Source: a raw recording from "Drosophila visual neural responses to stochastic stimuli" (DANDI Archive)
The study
The authors image neurons of the motion-detection circuit in the optic lobe of living fruit flies by two-photon microscopy during visual stimulation. They alter ion channel expression in single cell types to ask how the timing of excitatory and inhibitory inputs to the direction-selective T4 and T5 cells relates to the speed tuning of motion detection.

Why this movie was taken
It is one of many recordings made to measure the responses of individual cell types. This is a female control fly (Tm3_ArcLD, no manipulation listed); other flies in the set carry RNAi against slowpoke or cacophony in Tm3. Tm3 neurons, excitatory medulla inputs to T4, carry the voltage indicator ArcLight, which dims slightly on depolarisation. One grey panel shows fluorescence (930 nm excitation). The clip runs 0 to 59.69 s, 195 frames about 0.31 s apart, each averaging 4 raw frames (5671-6450 of 10060); times assume 13 Hz, although the series header says 3 Hz. The stimulus shown and the scale are not recorded. Voltage signals may be too small to see. Horizontal stripes or uniform flicker are probably stray stimulus light. Stored frames appear motion-corrected, which can leave black margins and jumps; 1 px smoothing, fixed contrast, enlarged 2x; orientation may be rotated or mirrored. The clip was not chosen for its content and may be uneventful.

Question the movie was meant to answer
Does the ArcLight fluorescence of Tm3 neurons change over time during a visual stimulation session, and if so, where and how fast?

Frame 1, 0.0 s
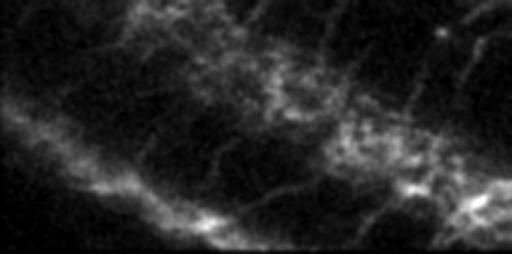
Tm3 neurons carry the ON signal toward direction-selective T4 cells. In earlier work, brightening lowers the glutamate signal at Tm3 dendrites in M1 and M5, and Tm3's ON responses need glutamate- and GABA-gated chloride channels somewhere in the circuit, though not the glutamate channel in one cell type alone (PMC6845231). Tm3 then depolarises and is thought to release acetylcholine onto T4 dendrites in medulla layer M10 (PMC5435463). T4 compares this fast excitation with differently timed, spatially offset inputs, so Tm3's kinetics help set the speed to which T4 is tuned. Slowpoke (a BK-type potassium channel) and cacophony (a voltage-gated calcium channel) could shape those kinetics, and this unmanipulated fly provides the baseline. ArcLight sits in the Tm3 membrane, so depolarisation should appear as slight dimming, and averaging over about 0.31 s will blunt brief responses.

The Tm3 arbors form two roughly parallel layers: a broad, patchy meshwork, where neighbouring cells' branches overlap, and a narrower, more continuous band. Thin neurites in the space between them, and others on the far side of the meshwork, fit columnar cells that branch only in certain layers. The two are probably separate Tm3 strata, perhaps outer medulla and M9/10, but the frame alone cannot assign them. The brightest spots probably mark dense membrane or high indicator expression rather than activity. The labelled arbors look intact, but one frame cannot reveal whether Tm3 is resting or responding.

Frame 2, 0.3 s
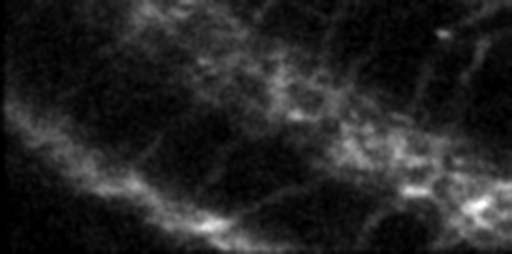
Tm3 shows no clear voltage response over this first 0.3 s. The meshwork is about 4% dimmer and the narrow band about 3% dimmer than in the first sample, the direction depolarisation would produce, but the arbors also blur and slip slightly sideways. The brain has probably moved during the 0.31 s average, as muscle activity or haemolymph pumping commonly makes it do in living flies, so a drop lasting one sample cannot be assigned to Tm3.

Several thin neurites weaken while another strengthens, and varicosities in the meshwork fade beside others that sharpen. Neurites cannot grow or retract that fast. They are so dim that photon-counting noise alone alters them by 5-10% per sample and their visible outline by more, so these single-sample differences say nothing about Tm3. The brightest patches in both layers persist, in keeping with dense membrane or strong ArcLight expression.

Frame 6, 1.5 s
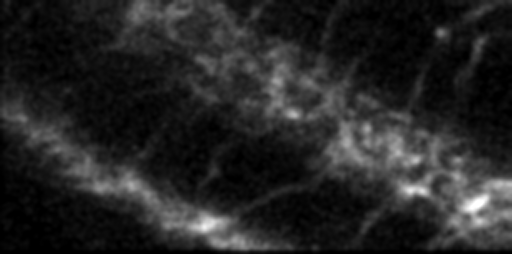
Tm3 shows no lasting dimming: by 0.6 s both layers are back above their 0.3 s level, and they stay within about 2% of each other to 1.5 s. The earlier drop therefore lasted a single sample, as expected of a brief movement or a random fluctuation.

The fine neurites look crisper or fainter from one sample to the next, but taken together over these 1.5 s they keep their courses. Photon noise in such dim processes is enough to break them up in any one sample, so neither growth, voltage nor a change of depth is needed. One thin neurite runs unbroken from the bright patch in the narrow band to the meshwork's inner edge, supporting the view that both layers belong to the same Tm3 cells. Near the brightest meshwork patches, labelled branches encircle a dark core, probably a bundle of unlabelled neurites or a trachea.

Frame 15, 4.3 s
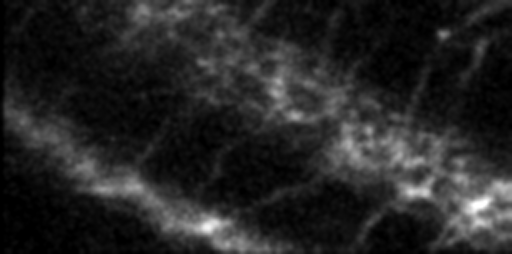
Tm3 shows no sustained or propagating voltage change across these 2.8 s. Both layers rise and fall together by about 1% from sample to sample, peaking about 3% high at 2.8 s, and return to the same mean. Because both strata share this flicker, it could be a common Tm3 signal or a fluctuation in excitation light, and one sample cannot decide between them.

The two small varicosities beside the dark core, like the thinner neurites, vary no more than photon noise predicts. A slightly wider black margin at 4.3 s shows that the brain has shifted a little sideways.

Taken over the whole interval, two thin neurites from near the narrow band lead toward the meshwork beside the fully joined one. These parallel processes strengthen the case for Tm3 axons linking two synaptic layers. The dark core stays in place, supporting a fixed unlabelled structure.

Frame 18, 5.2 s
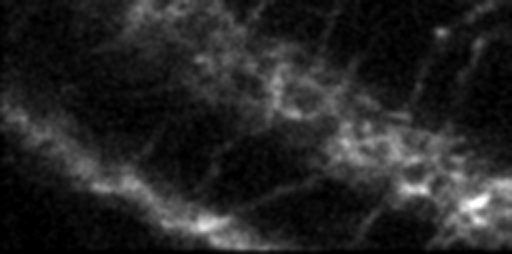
Tm3 shows no resolvable voltage response in this 0.9 s. The meshwork holds to within about 1%, the narrow band dims by about 3% by 5.2 s without the meshwork following clearly, and the brightest patches keep their intensity. The outer neurites and the curved process at the meshwork's inner edge look longer or shorter from sample to sample, within what photon noise produces in processes this dim. A black margin moves to another edge at 4.9 s, so the brain has shifted sideways.

Branches form a ring around a second dark centre, away from the core noted earlier. Several such gaps make a lone trachea less likely: Tm3 arbors probably border unlabelled neurites or other cells' terminals. In M9/10, Tm3 processes are known to lie in the spaces between columns rather than within them (PMC5435463), but this layer has not been identified.

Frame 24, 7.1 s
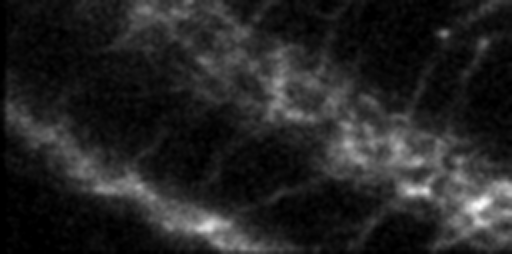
Tm3 gives no voltage signal that can be separated from brain movement. The meshwork brightens to about 4.5% above its mean at 6.5 s, the narrow band much less, and both then fall to about 2% below it at 7.1 s. The brightest patch falls further, about 7% below its mean. Depolarisation would dim ArcLight this way, but the whole section also blurs at 7.1 s and a black margin opens along another edge. A sideways slip during the 0.31 s average explains the extra dimming of a small bright structure, because blur spreads its light, though it cannot exclude a small shared voltage component.

Throughout the interval the neurites crossing the gap between the layers and the beaded outer neurites beyond the meshwork keep their positions. The outer ones reach the meshwork's edge and probably continue the same Tm3 cells toward another stratum or their cell bodies, though which is unresolved.

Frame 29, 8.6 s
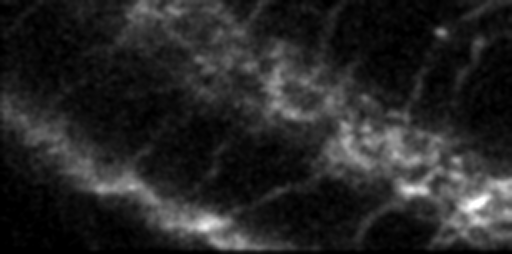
Tm3 shows no lasting voltage change over this 1.5 s. The meshwork's brightest patch is still about 3% low at 7.4 s and back at its usual level by 7.7 s, after the blur at 7.1 s has gone, so that dimming was probably movement. The section blurs again at 8.3 s, when the process joining the layers looks about 15% weaker, and by 8.6 s both layers are about 4-5% brighter than at 8.3 s. A hyperpolarisation of all Tm3 cells could brighten them together, but the blur clears in the same sample, and changes this brief also occur as random flicker. At one sample per 0.31 s, faster motion could be aliased, so no rhythm can be matched to a particular muscle or pump.

The curved process at the meshwork's inner edge arches over a rounded unlabelled space, much larger than the dark core. Tm3 neurites probably skirt a trachea or a large unlabelled profile there.

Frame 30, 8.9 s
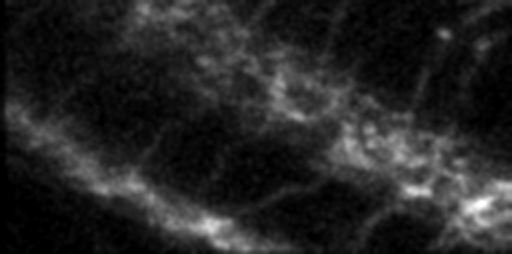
Tm3 dims by about 3-4% in both layers together over this 0.3 s, returning from a brief high at 8.6 s to near its average. A shared depolarisation would do this, but the arbors also blur and a black margin changes edge, so the brain has slipped sideways during the average, and the drop cannot be assigned to voltage.

Some thin neurites between the layers weaken while others do not, and the outer neurites vary in visible length. In these dim processes photon noise gives unrelated changes of this size from one sample to the next. The brightest patches in both layers stay bright.

Beside the dark core, the lower varicosity appears joined to a thin branch along the core's edge. These varicosities are therefore plausibly swellings on continuous Tm3 branches, perhaps synaptic sites, although noise or overlap within the optical section could mimic the connection.

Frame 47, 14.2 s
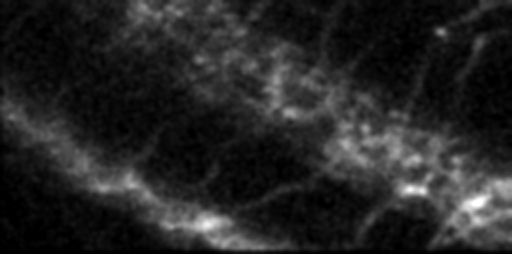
Tm3 shows no sustained or spreading voltage change over these 5.3 s. Both layers keep the same mean and the densest patches hold their shape, with no trend toward dimming. The clearest shared event is at 11.1 s, when both layers dim by about 3% for a single sample and recover in the next. Depolarisation of many Tm3 cells could do this, but so could a fluctuation in excitation light, and it is not repeated within the interval.

The outer neurites, the varicosities beside the dark core and the two short neurites near the narrow band all keep their places. Their apparent fading and return from sample to sample is no larger than photon noise predicts, so they are separate, persistent processes. Labelled branches flank the large unlabelled space on both sides, supporting a fixed trachea or large unlabelled profile. Brief responses confined to single columns remain untested.

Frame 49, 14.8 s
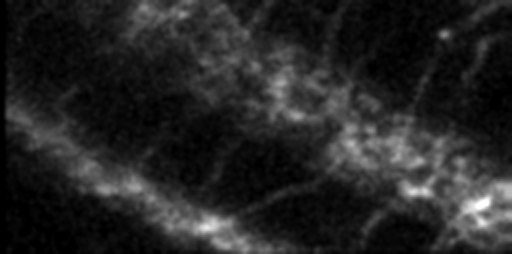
Tm3 shows no voltage change separable from its usual flicker in these 0.6 s. Both layers dip by about 2% at 14.5 s and recover by 14.8 s. The elongated patch at the meshwork's inner edge is lower at 14.8 s than at 14.2 s, as depolarisation would make it, but the change falls within the scatter expected of so small an area. The brighter patch beside the large unlabelled space holds its intensity. A black margin opens by 14.8 s, so the brain has slipped sideways, which could also redraw a patch's outline.

The two short neurites near the narrow band and the process joining the layers change by only a few percent, less than photon noise.

The outer neurite can be traced from its bead right to the meshwork's edge and apparently into it. This strengthens the earlier suggestion that outer neurites belong to the same Tm3 cells, though overlap within the optical section could mimic the join.

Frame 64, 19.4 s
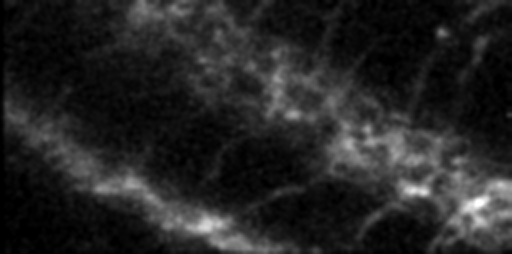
Tm3 dims briefly and as a whole at 18.5 s: the meshwork falls about 4% and the narrow band about 5% below their means for one sample, then both recover by 18.8 s. The arbors stay sharp and keep their pattern, so they dim in place, as depolarisation of many Tm3 cells would make them do. A dip in excitation light would look the same, and with no stimulus record the two cannot be told apart. Otherwise both layers show no sustained or spreading change over these 4.6 s.

The fine processes look different in single samples, but over the interval each keeps its course, and their fluctuations match photon noise. The elongated patch remains one dense streak with its arm attached. Another thin process crosses the gap between the layers farther from the large unlabelled space, probably from a neighbouring Tm3 cell. The curved process skirting that space comes up to the elongated patch, though overlap could mimic a join.

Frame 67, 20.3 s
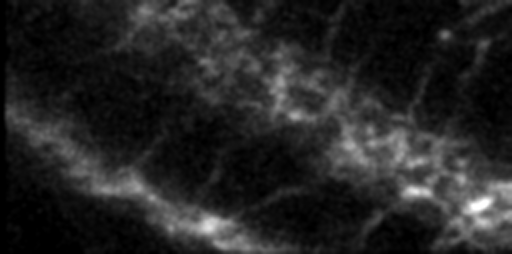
Tm3 shows no sustained voltage change in this 0.9 s. Both layers recover from about 2% below their means at 19.4 s to 2-3% above them at 19.7 s, then return to average by 20.3 s. The brightest patch beside the large unlabelled space follows, from about 4% low to 5% high. Hyperpolarisation would brighten ArcLight, and the patch moves with the arbors as a whole, so a shared fluctuation, in voltage or in excitation light, is likelier than a change local to that patch.

The short neurites near the narrow band and the process joining the layers gain and lose visible length independently. Their small photon counts explain this without any change of section.

The curved process skirting the space ends close to the elongated patch, and a faint rim passes beneath it, so whether the two join remains open.

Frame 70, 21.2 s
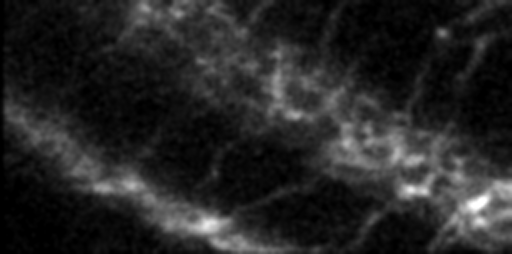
Tm3 brightens slightly in both layers: at 20.6-21.2 s the meshwork averages about 2.5% and the narrow band about 3.5% above their means, up from near average at 20.3 s. The arbors keep their pattern, so they brighten in place. A shared hyperpolarisation would do this, and so would a rise in excitation light, which the movie cannot distinguish. The change is only about twice the usual sample-to-sample flicker.

The process joining the layers and the short neurites near the narrow band keep their courses, and changes in their visible length do not exceed photon noise. The neighbouring short neurite is hooked and carries a small bead along its length.

The elongated patch has an arm running up beside the dark core, so it may be a Tm3 branch point. The curved process ends close to the patch, leaving their connection unresolved. A further outer neurite meets a different part of the meshwork, consistent with several parallel Tm3 processes.

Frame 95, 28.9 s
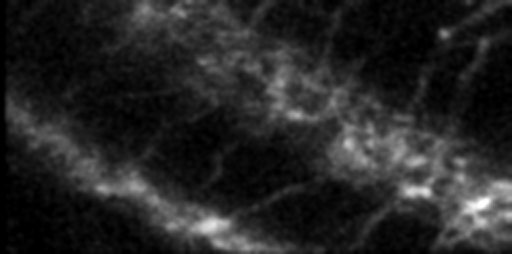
Tm3 dims suddenly across both layers early in this interval. Between 21.2 and 21.5 s brightness drops by about 5% from the preceding high, and at 21.5-22.5 s the meshwork stays about 2.5% and the narrow band about 1% below their means. Both are back to average by 22.8 s. The arbors do not blur and keep their pattern, so this looks like dimming in place, as a depolarisation shared by many Tm3 cells would give. A change in excitation light could do the same, and random flicker only rarely gives so large a step. Without stimulus timing it remains a candidate response. The remaining 6 s show only small fluctuations and no trend.

The fine branches persist, varying no more than photon noise. The arm beside the dark core stays attached to the elongated patch, which fits a Tm3 branch point. The two short neurites are parallel processes leading from near the narrow band toward the meshwork, probably axons of neighbouring Tm3 cells.

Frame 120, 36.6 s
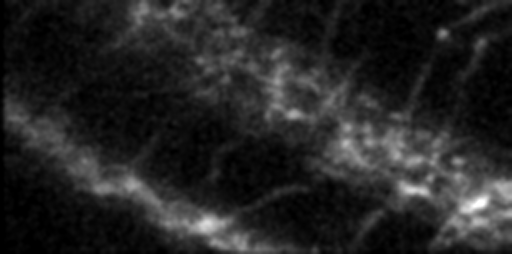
Tm3 shows no sustained or spreading voltage change over these 7.7 s. This is a quiet stretch: both layers fluctuate by only about 1%, with no trend, until the narrow band dips about 3% and the meshwork about 1% in the last sample at 36.6 s. Bleaching or a tonic shift in membrane potential is not apparent here.

The two short neurites near the narrow band look faint at 31.4 s, when one is about 13% below its mean and its hooked neighbour is nearly unchanged. The process joining the layers is also about 15% low in that sample, while the layers do not dim with it. Photon noise in single samples readily produces such differences, so neither depolarisation nor movement through focus is required.

Taken over the interval, the elongated patch, its arm, the joining process and the outer neurites all keep their shape. A further thin process enters the meshwork beside the second dark centre, probably an outer neurite of another Tm3 cell.

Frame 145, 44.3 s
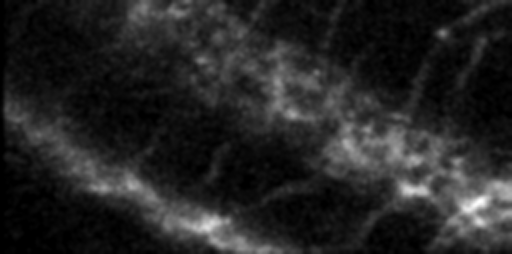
Tm3 shows the clearest shared dimming so far. At 37.5-38.5 s the narrow band averages about 3.5% and the meshwork about 2.5% below their means, with one brighter, blurred sample at 37.8 s and a lowest point of about 5% at 38.5 s. Both layers rebound to about 2% above their means by 38.8 s. At the lowest point the arbors are sharp and keep their pattern, so they dim in place, which movement through focus would not do. A depolarisation shared by many Tm3 cells fits, but so does a drop in excitation light, and the stimulus is unknown. A smaller dip of 1-3% follows at 40.3-41.2 s, and the layers then stay near average.

The thin processes persist with fluctuations that match photon noise. The arm beside the dark core stays attached to the elongated patch, which favours a Tm3 branch point, and the curved process skirting the large space reaches close to that patch, though overlap in depth is possible.

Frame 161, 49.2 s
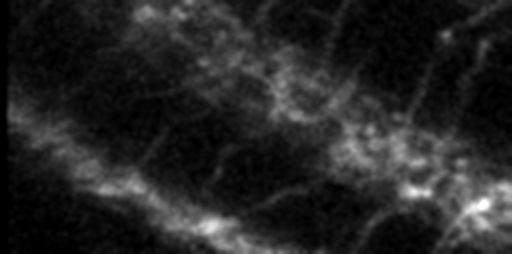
Tm3 shows no sustained or spreading voltage change over these 4.9 s. Both layers stay within about 2% of their means and end where they began, and the densest patches do the same, so this is another quiet stretch with no sign of a tonic shift in potential.

The hooked short neurite and the other thin processes brighten and fade by amounts that photon noise explains. The second outer neurite, whose inner part is very dim, can be followed to near the meshwork's edge when the samples are taken together. It runs beside the first, so the two are probably processes of neighbouring Tm3 cells. Across the gap, the other short neurite leads toward the meshwork, again fitting an axon that links the strata.

The arm beside the dark core remains attached to the elongated patch. The curved process ends close beneath that patch and a rim continues past it, so a link between them remains unproven.

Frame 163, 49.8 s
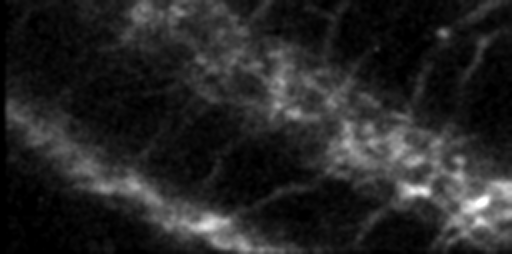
Tm3's meshwork brightens by about 3% between 49.5 and 49.8 s, reaching 4% above its mean, while the narrow band rises only 1% above its own. The elongated patch is about 10% above its mean in the same sample. Hyperpolarisation would brighten ArcLight, but only one sample is affected, and it is also one of the sharpest in focus, so better stillness during the average may account for part of it. No sustained response can be claimed from 0.6 s.

The ring around the second dark centre, the forked branch beneath the brightest patch and the outer neurites look redrawn at 49.8 s. Photon noise alters such fine outlines in every sample, so this does not show that a different section has been reached. Across the gap, the process joining the layers still runs from the narrow band's bright patch to the meshwork, and the hooked neurite leads toward the meshwork beside it, again fitting Tm3 axons.

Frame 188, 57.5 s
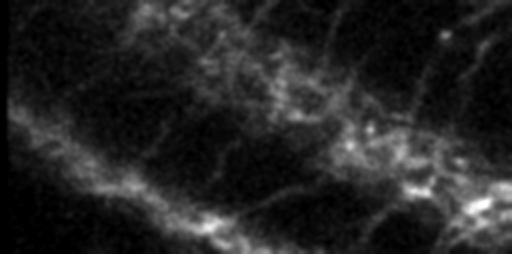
Tm3 shows no clear response over these 7.7 s. After 49.8 s both layers settle about 1% below their whole-session mean and fluctuate around that level, so they are slightly dimmer than at the start. The decline over nearly a minute is about 2% in both layers, which fits mild bleaching better than a voltage change, although a very small tonic depolarisation would look the same. Single samples still dip by 2-4% together, as at 56.6-56.9 s, without a lasting shift.

The short neurite near the narrow band is about 19% below its mean at 55.1 s, while its hooked neighbour is unchanged. This is within the scatter photon noise gives such a thin process, and it keeps its course over the interval. The ring around the second dark centre is closed when the samples are taken together. The arm beside the dark core stays attached to the elongated patch, which again favours a Tm3 branch point.

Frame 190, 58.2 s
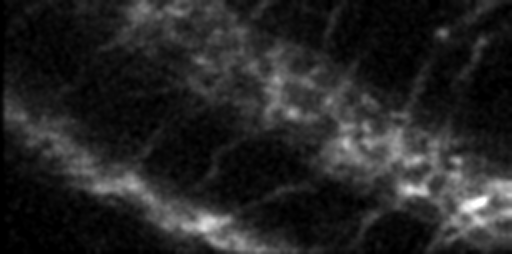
Tm3 shows no voltage response in this 0.6 s. At 57.8 s both layers are 1-2% lower than at 57.5 s and are near average again by 58.2 s, a change no larger than the usual flicker. The thin axons between the layers do not fade together: the middle of the process joining the layers is about 14% below its mean and the hooked neurite 8%, but the other short neurite is 7% above its own. A shared depolarisation would move them the same way, so photon noise is the simpler explanation. The section is also slightly blurred at 57.8 s, as if the tissue moved during the 0.31 s average.

At 58.2 s the hooked neurite can be followed almost unbroken from near the narrow band to the meshwork's inner edge, as expected of a Tm3 axon linking the strata. The first outer neurite is clear along its course to the edge. The arm beside the dark core is still attached to the elongated patch.

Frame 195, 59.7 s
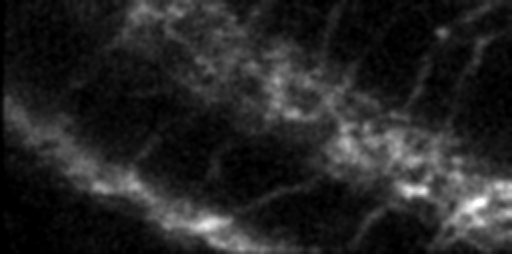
Tm3 ends the clip without a sustained response. Over these 1.5 s both layers sit about 1% below their session means and are back at average in the last sample, and the brightest patches follow within their usual scatter. The thin axons keep their courses, with changes in visible length that photon noise explains. The second outer neurite can be followed from its bend toward the meshwork's edge, and a branch continues outward from the bend, supporting a Tm3 process that extends beyond this layer.

Over the minute, Tm3 shows a decline of about 2% in both layers, as mild bleaching would give, and no large tonic shift in potential. It may not have been silent: both layers flicker together by about 1.5% from sample to sample, and dimmed together by up to about 5% at 18.5, 21.5-22.5 and 37.5-38.5 s. Those dips occur in place, so they could be shared depolarisations, but only stimulus timing or a record of excitation light could separate them from instrument fluctuation.

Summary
Tm3 neurons relay the ON signal: in earlier work, brightening lowers glutamate at Tm3 dendrites, and relief from glutamatergic and GABAergic inhibition across several synapses lets Tm3 depolarise (PMC6845231) and excite T4 dendrites in M10. ArcLight in the Tm3 membrane should then dim slightly.

Tm3 arbors here form a broad, patchy meshwork and a narrower, continuous band, probably two medulla strata. Several parallel neurites cross the gap, and at least one joins the layers throughout, as expected of Tm3 axons. Outer neurites beyond the meshwork probably continue the same cells.

The fine branches keep their courses for the whole minute. Their apparent fading and return in single frames matches photon noise, not growth, local voltage or rocking through focus. Real movement is limited to small sideways slips and occasional blurred frames, as at 0.3, 7.1 and 8.3 s. Above that noise, both layers flicker together by about 1.5%, and fade by about 2% over the minute.

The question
This movie answers the question only partly. Tm3 fluorescence does change over time, mainly in both layers at once. Most changes last one 0.31 s frame. The largest are a one-frame dip of 4-5% at 18.5 s, a drop of about 5% from a preceding high between 21.2 and 21.5 s that lasts about 1.2 s, and a dip at 37.5-38.5 s that deepens to about 5% and recovers by 38.8 s. The arbors dim in place, without blurring at the low points, so these are candidates for shared depolarisation. A change in excitation light would look the same, and no stimulus record is available to decide.

No sustained or spreading response appears. Averaged over 3 s, the layers stay within about 1% of their slow decline, and a steady rhythm of about 1% (tested at 0.25 Hz) would usually have been detected; none was. Responses in single columns are less well tested: a 5% local dip lasting 3 s would be missed about four times in ten, and briefer ones more often.

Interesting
1. Tm3 branches border several unlabelled spaces, including a large one skirted by a curved process. Small ones may hold other columnar neurites, and the large one a trachea. Their persistence is clear; their identity is a guess. Co-labelling neurons and tracheae, or electron microscopy, could test it.

2. The elongated patch at the meshwork's inner edge stays bright throughout, with an arm attached whenever several frames are combined. It may be a Tm3 branch point or a synapse-rich swelling. Confidence is moderate for dense membrane and low for synapses. A depth stack of sparsely labelled Tm3 cells with a presynaptic marker would distinguish these.

3. The two outer neurites each carry a bead or bend at a similar distance from the meshwork, with a branch continuing outward. Tm3 may turn there, toward another medulla stratum, its cell body or, on leaving the medulla, the lobula. The bends are clear, the destination unknown. Tracing single cells beside a neuropil marker would decide, and help assign the strata.

